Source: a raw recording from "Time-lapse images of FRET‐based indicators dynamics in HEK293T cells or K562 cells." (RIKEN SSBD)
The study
Clustered protocadherins are cell-surface adhesion proteins involved in neuronal self-recognition. The collection tests FRET indicators of their binding between cells, comparing original with optimized linkers and matched with mismatched pairs.

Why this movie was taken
It is one of several recordings of a mismatched pair with optimized linkers. Two separately transfected live human HEK293T populations were mixed and imaged 24 h later. One expresses mouse γB2 with donor mTurquoise2 in EC1; the other a γB2 chimera (EC2-EC3 from γA3) with acceptor Venus in EC5. Both lack the intracellular domain. Both panels show the same 27.6 x 7.2 µm field: top, cyan, donor (405 nm excitation); bottom, yellow, acceptor excited directly at 515 nm, not a FRET channel. Single confocal plane, 60 frames about 1.04 s apart, 0 to 61.6 s. Between frames 10 (9.3 s) and 11 (10.5 s), a full-power 515 nm pulse was aimed at an undrawn 2.8 µm circle, about 42% from the left and 50% from the top of each panel, to bleach Venus. Donor brightening there would indicate FRET. Images are smoothed and enlarged 3x, without drift or fading correction; contrast is fixed separately per channel, and the brightest pixels saturate. Temperature unknown.

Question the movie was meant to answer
Does donor signal at the targeted contact change after the acceptor-bleaching pulse, and how do both channels behave there and elsewhere over the minute?

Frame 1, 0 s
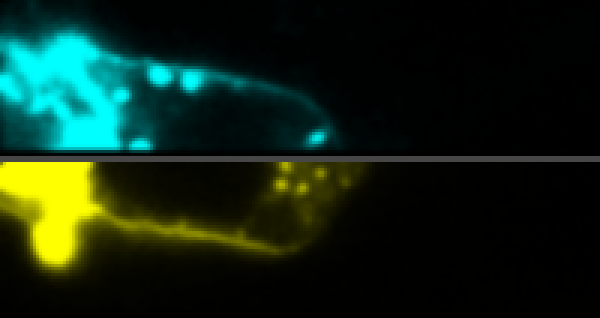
Two neighbouring HEK293T cells, each making one half of a protocadherin pair, lie side by side. The donor cell lies below a shared border and carries γB2-mTurquoise2; the acceptor cell lies above it and carries the Venus chimera. In other work, clustered protocadherins bind between cells as antiparallel EC1–EC4 dimers, with EC2–EC3 contributing much of the specificity (PMC5001838, PMC5106212). This arrangement would bring donor EC1 near acceptor EC5, so swapping in γA3 EC2–EC3 should weaken recognition. If the proteins nevertheless bind, Venus would drain energy from mTurquoise2, and bleaching Venus would brighten the donor.

Before the pulse, both proteins have reached the border: a thin donor line and a thin acceptor line follow the same path through the targeted region, to within about 0.15 µm. The membranes are therefore closely apposed, but light microscopy cannot tell binding from mere proximity, and other adhesion molecules could hold the cells together. The donor line weakens gradually, about twofold across the target, and continues beyond the overlap without a clear step, so γB2 is not obviously trapped at the contact; haze from nearby puncta may brighten the near end.

Much protein is elsewhere. Saturated masses in both channels are probably internal pools, perhaps secretory or endosomal, and the puncta are probably vesicles. A Venus mass bulges across the line of the border and overlaps the donor pool, so the cells may interlock or lie over one another there. FRET cannot yet be judged.

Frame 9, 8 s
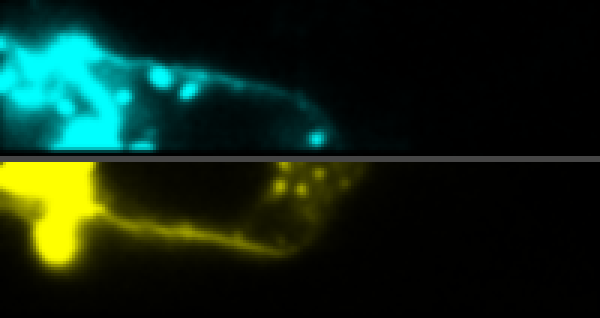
The contact holds nearly still while protein-carrying compartments in the donor cell move behind it. This is still the baseline, before the pulse. The donor and acceptor membranes keep the same path through the targeted region, so the cells remain apposed, but stable apposition alone does not show that γB2 binds the chimera.

One of the two large γB2-mTurquoise2 puncta under the border shifts inward by roughly 0.4 µm and becomes elongated, while its neighbour stays close to its original place. This is probably a vesicle being moved along the cytoskeleton or reshaped, though part of it may have left the confocal plane. The large donor pool also rearranges, as expected of a dynamic membrane compartment. The acceptor cell's puncta barely move.

Venus along the contact stays essentially steady, and the acceptor puncta lose only a few percent, so imaging alone bleaches little in these 8 s. A sudden loss at the target could therefore be assigned to the pulse, while any donor change must still be judged against vesicle traffic.

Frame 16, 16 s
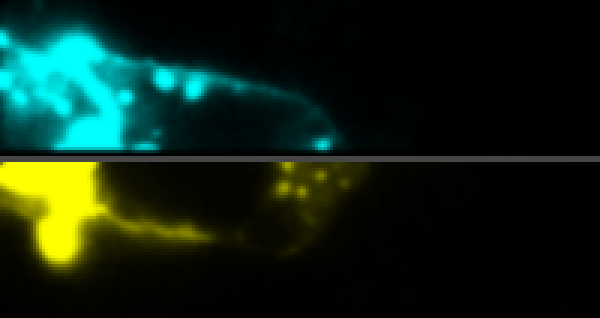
The pulse removes about nine tenths of the Venus signal at the centre of the targeted contact, but the donor does not visibly brighten. Before it, the acceptor line runs unbroken along the border. In the first frame afterwards, only traces remain over nearly 4 µm, longer than the 2.8 µm circle, and the line tapers off over about a micrometre on the near side; contact membrane still farther away loses about a tenth. Nearby acceptor puncta remain. The γB2-mTurquoise2 membrane in the target stays continuous and changes by no more than about 5%, close to its frame-to-frame scatter. In matched γB2 recordings of this collection, the same pulse brightens the donor by a quarter to a half. The mismatched chimera therefore draws little energy from γB2 here. This fits weak recognition, but a gain of a few percent could be hidden, and lack of FRET does not prove lack of binding.

The Venus gap keeps its edge for about five seconds, so little unbleached chimera has entered. Slow diffusion, crowding or trapping at the contact could explain this; the missing intracellular domain makes direct cytoplasmic anchoring less likely.

Donor-cell traffic continues: one punctum beneath the border rounds up, and another moves along the cell's far edge. Both lie outside the bleached stretch.

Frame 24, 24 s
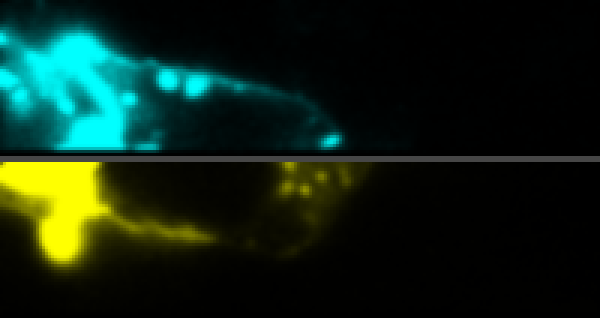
The bleached chimera is still not replaced at the contact about 14 seconds after the pulse. The Venus-bright membrane still ends at the near side of the target; its slight advance, under 0.2 µm, matches a small shift of both cells, so it is not refilling. In other HEK293 contacts, LI-cadherin, which lacks firm cytoplasmic links, diffuses at about 0.1 µm² per second (PMC3478510) and would cover more than a micrometre in this time. The chimera is thus unusually slow, probably held by crowding or cis association. The dim membrane on the far side also offers little unbleached protein.

One faint Venus speck in the gap moves roughly 0.4 µm away from the bright edge, mostly by 20 s, perhaps a small vesicle or membrane patch.

γB2-mTurquoise2 along most of this stretch shows no delayed rise. Only its near end, beside the large puncta, has crept up by about a tenth. That creep was already under way before the pulse, so drift or vesicle glow explains it better than lost FRET, which should brighten the donor at once.

Traffic continues outside the target: the donor punctum at the cell's far edge moves outward and elongates, while a dim one becomes distinct nearby from about 18 s.

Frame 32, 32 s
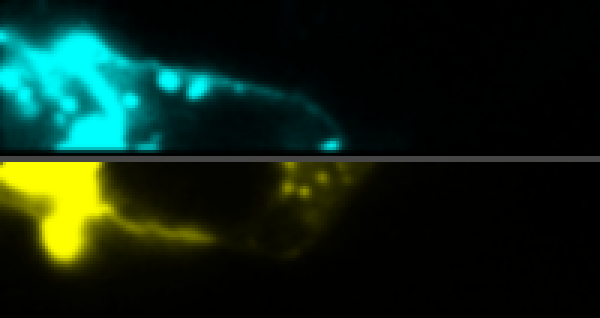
The Venus gap at the targeted contact still has not refilled about 22 seconds after the pulse. The edge of the bright acceptor membrane stays where it was, and the faint speck inside the gap has nearly stopped and remains dim. This strengthens the case for slow exchange of the chimera, though a small recovery could be masked by continued imaging bleaching. γB2-mTurquoise2 along the same stretch remains continuous and faint, again without a visible rise.

The donor cell's compartments stay active away from the contact. Beside its large internal pool, an elongated compartment becomes rounder. By 27 s a small punctum is distinct about 0.7 µm from it, closes up against it at 29 s, and is separate again on another side by 31 s. It could be a vesicle budding from or docking with a larger endosome, or two compartments passing in and out of the plane. At the cell's far edge, the bright punctum shifts about 0.4 µm away from the contact after 29 s, and its dim neighbour is no longer visible.

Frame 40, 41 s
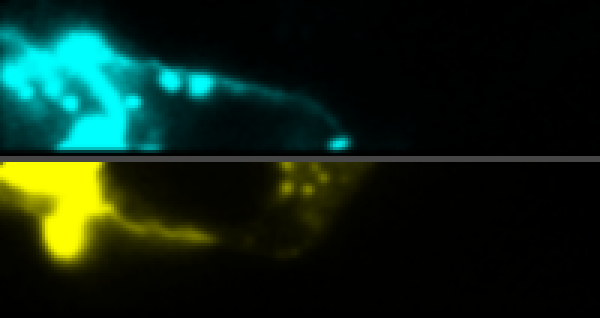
The bleached chimera remains unreplaced at the contact about 31 seconds after the pulse. The unbleached membrane still ends at the same edge of the gap, and only faint traces lie beyond it. γB2-mTurquoise2 across from it stays dim: one small spot on the line softens, but the stretch as a whole does not visibly brighten, so the frames still give no sign of FRET.

Vesicle traffic in the donor cell carries on regardless. The small punctum beside the large internal pool dims against the pool's edge at 33 s and is gone by 35 s. It may have fused or left the focal plane, which one optical section cannot distinguish. A neighbouring compartment stretches out at 35–37 s, then shortens into a rounder body by 41 s, perhaps pulled by motors and then released. At the cell's far edge, the bright punctum moves about 0.4 µm outward, mostly by 37 s, then nearly stops; this slow creep is more like tethered motion than a sustained motor run.

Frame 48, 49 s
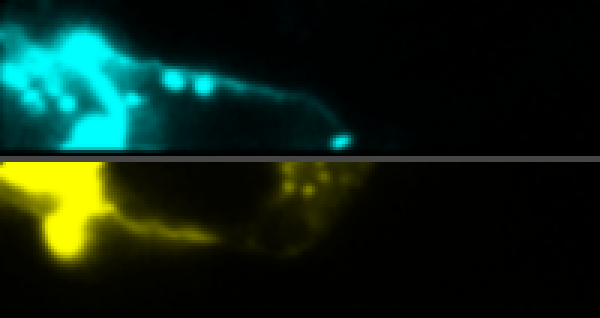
The chimera still does not refill the targeted contact about 39 seconds after the pulse. The unbleached acceptor membrane keeps its edge, and the faint speck inside the gap stays in place at about the same brightness, so this vesicle or patch is neither spreading along the membrane nor delivering visible Venus to it. The acceptor line and puncta outside the target also dim slightly, probably from imaging bleaching, so a very small recovery could be hidden. γB2-mTurquoise2 along the stretch stays continuous and faint, with no late jump.

Donor-cell traffic briefly becomes visible near the far edge, beyond the bleached stretch. A dim punctum comes into view inside the cell at 43 s, lies brighter and about 0.7 µm closer to the membrane at 44 s, weakens, is roughly 0.7 µm nearer the bright tethered punctum by 46 s, and is no longer separate at 47 s. If it is one vesicle, steps of this size within about a second fit motor transport, and it then probably left the focal plane or reached the tethered punctum; fusion with the membrane is possible but unproven. Beside the large internal pool, one low compartment fades after 42 s and another punctum grows a short tail by 48–49 s, suggesting continued membrane reshaping.

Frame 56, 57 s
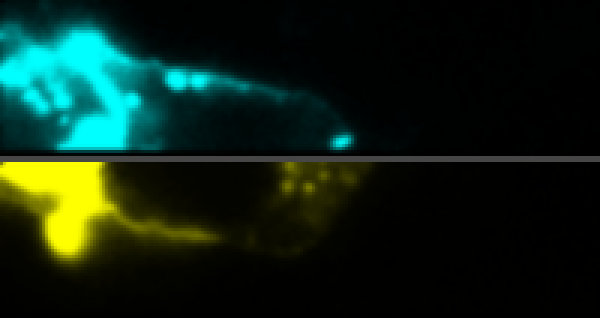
The targeted contact still shows neither refilling with unbleached Venus chimera nor a visible donor jump about 47 seconds after the pulse. The edge of the acceptor membrane stays put apart from the cells' slow drift, so lateral exchange remains slow on this timescale. The faint speck inside the gap persists at the same place, so it is a lasting small structure rather than the front of returning protein. γB2-mTurquoise2 on the opposing membrane stays thin and faint, so any FRET from the mismatched pair is too small to see here.

Meanwhile, one of the two large donor puncta under the border, outside the bleached stretch, closes on its neighbour in two steps. It tilts and elongates by 52 s, then jumps about 0.2 µm toward the membrane between 56 and 57 s, looking smaller. The two remain distinct, so this is probably short-range tethered or motor-driven movement, not fusion; the shrinkage may mean that part of it left the plane. Beside the internal pool, a small punctum emerges at 56–57 s below a compartment that had lengthened; it may have budded off or entered the focal plane.

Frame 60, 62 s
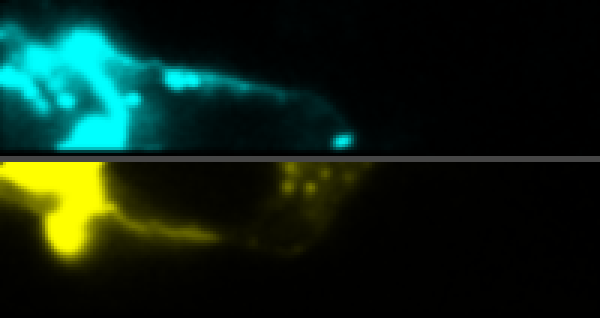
The minute ends with the targeted contact largely unchanged: about 51 seconds after the pulse, the Venus chimera still stops at the same edge apart from drift. γB2-mTurquoise2 opposite it remains thin and fairly faint, brightening only locally, by about a fifth, around a small spot on the line after 57 s. A local change this long after the pulse fits movement of that spot, not lost FRET. The pair therefore shows no clear FRET, consistent with weak mismatched recognition. Weak FRET, or binding that leaves the fluorophores too far apart, remains possible. The persistent gap again points to slow chimera exchange or little unbleached supply.

The two large donor puncta under the border, distinct at 57 s, meet by 58 s and stay joined, though two lobes remain at 62 s. They have probably docked or begun to fuse; saturation hides any narrow gap. Beside the internal pool, the small punctum blurs at 58 s and is gone by 60 s, so it probably left the focal plane or merged. One neighbouring compartment becomes continuous with the larger mass by 60 s, while the end of another rounds up as its link dims, suggesting ongoing tubule remodelling.

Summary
Two HEK293T cells hold their membranes together while each displays one half of a mismatched protocadherin pair. Before the pulse, γB2-mTurquoise2 and the Venus chimera follow the same border. The donor line weakens along it without a step where the overlap ends, so γB2 is not obviously trapped there. Binding that brought the fluorophores close would let Venus drain donor energy, so bleaching Venus should brighten mTurquoise2 at once.

Between 9.3 and 10.5 s, the pulse removes about 90% of Venus at the centre of the target and most of it along nearly 4 µm of contact. The donor membrane changes by no more than about 5% at the pulse. Later it creeps up at the near end, a trend that began before the pulse, and around one small spot after 57 s. The Venus gap persists: its edge advances only about as far as both cells drift, so little unbleached chimera enters.

The donor cell remains active throughout. Its internal pool remodels, small puncta appear and disappear at 27–35 s, 43–47 s and 56–60 s, and two large puncta beneath the border meet by 58 s.

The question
The movie answers this largely. Bleaching worked: the acceptor line is unbroken up to 9.3 s, interrupted from 10.5 s, and still interrupted at 61.6 s. The targeted donor membrane shows no clear step, at most about 5% against a frame-to-frame scatter near 2%. Measured the same way, two matched γB2 recordings of this collection jump by about 27% and 48%, and another mismatched recording does not change. A matched-size response would thus have been seen here. Outside the target, contact Venus loses about a tenth at the pulse and a further fifth by the end, probably from spread of the pulse and then imaging; donor changes mainly reflect vesicle movement and drift. This fits weak or absent mismatched recognition, as expected from strictly homophilic protocadherin binding in vitro (PMC8901172). It does not prove it: a gain of a few percent could be missed, and bound proteins may hold the fluorophores too far apart. Unbleached controls and more mismatched contacts would tighten the limit.

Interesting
1. The chimera barely refills the gap in 51 s, and its edge hardly broadens. The gap also persists in the two matched recordings and the other mismatched one, so the mismatch is not needed for slow exchange. Crowding or cis association could explain it, although the dim far-side membrane limits supply. For comparison, LI-cadherin at HEK293 contacts diffuses at about 0.1 µm² per second (PMC3478510). I am confident of the gap, less so of its cause. Compare recovery at contact and free membrane, with cis-interaction mutants and a lipid-anchored Venus control.

2. Two large γB2 puncta under the border approach from about 49 s and join by 58 s, still bilobed. They may be endosomes docking or beginning to fuse. Contact in this plane is clear, but fusion is uncertain because saturation hides narrow gaps. Use fast volumetric imaging with Rab5, Rab7 or LAMP1 and lower gain.

3. Both cells hold large bright masses, probably internal pools, although the proteins lack the intracellular domains known to promote retention (PMC4660814). Extracellular or transmembrane regions, or simply overexpression, may retain them. A Venus mass also overlaps the donor pool across the line of the border, so the cells may interlock or lie over one another, or material may have been exchanged. The overlap is clear; its nature is a guess. Test with ER, Golgi and endosome markers, surface labelling and a z-stack.

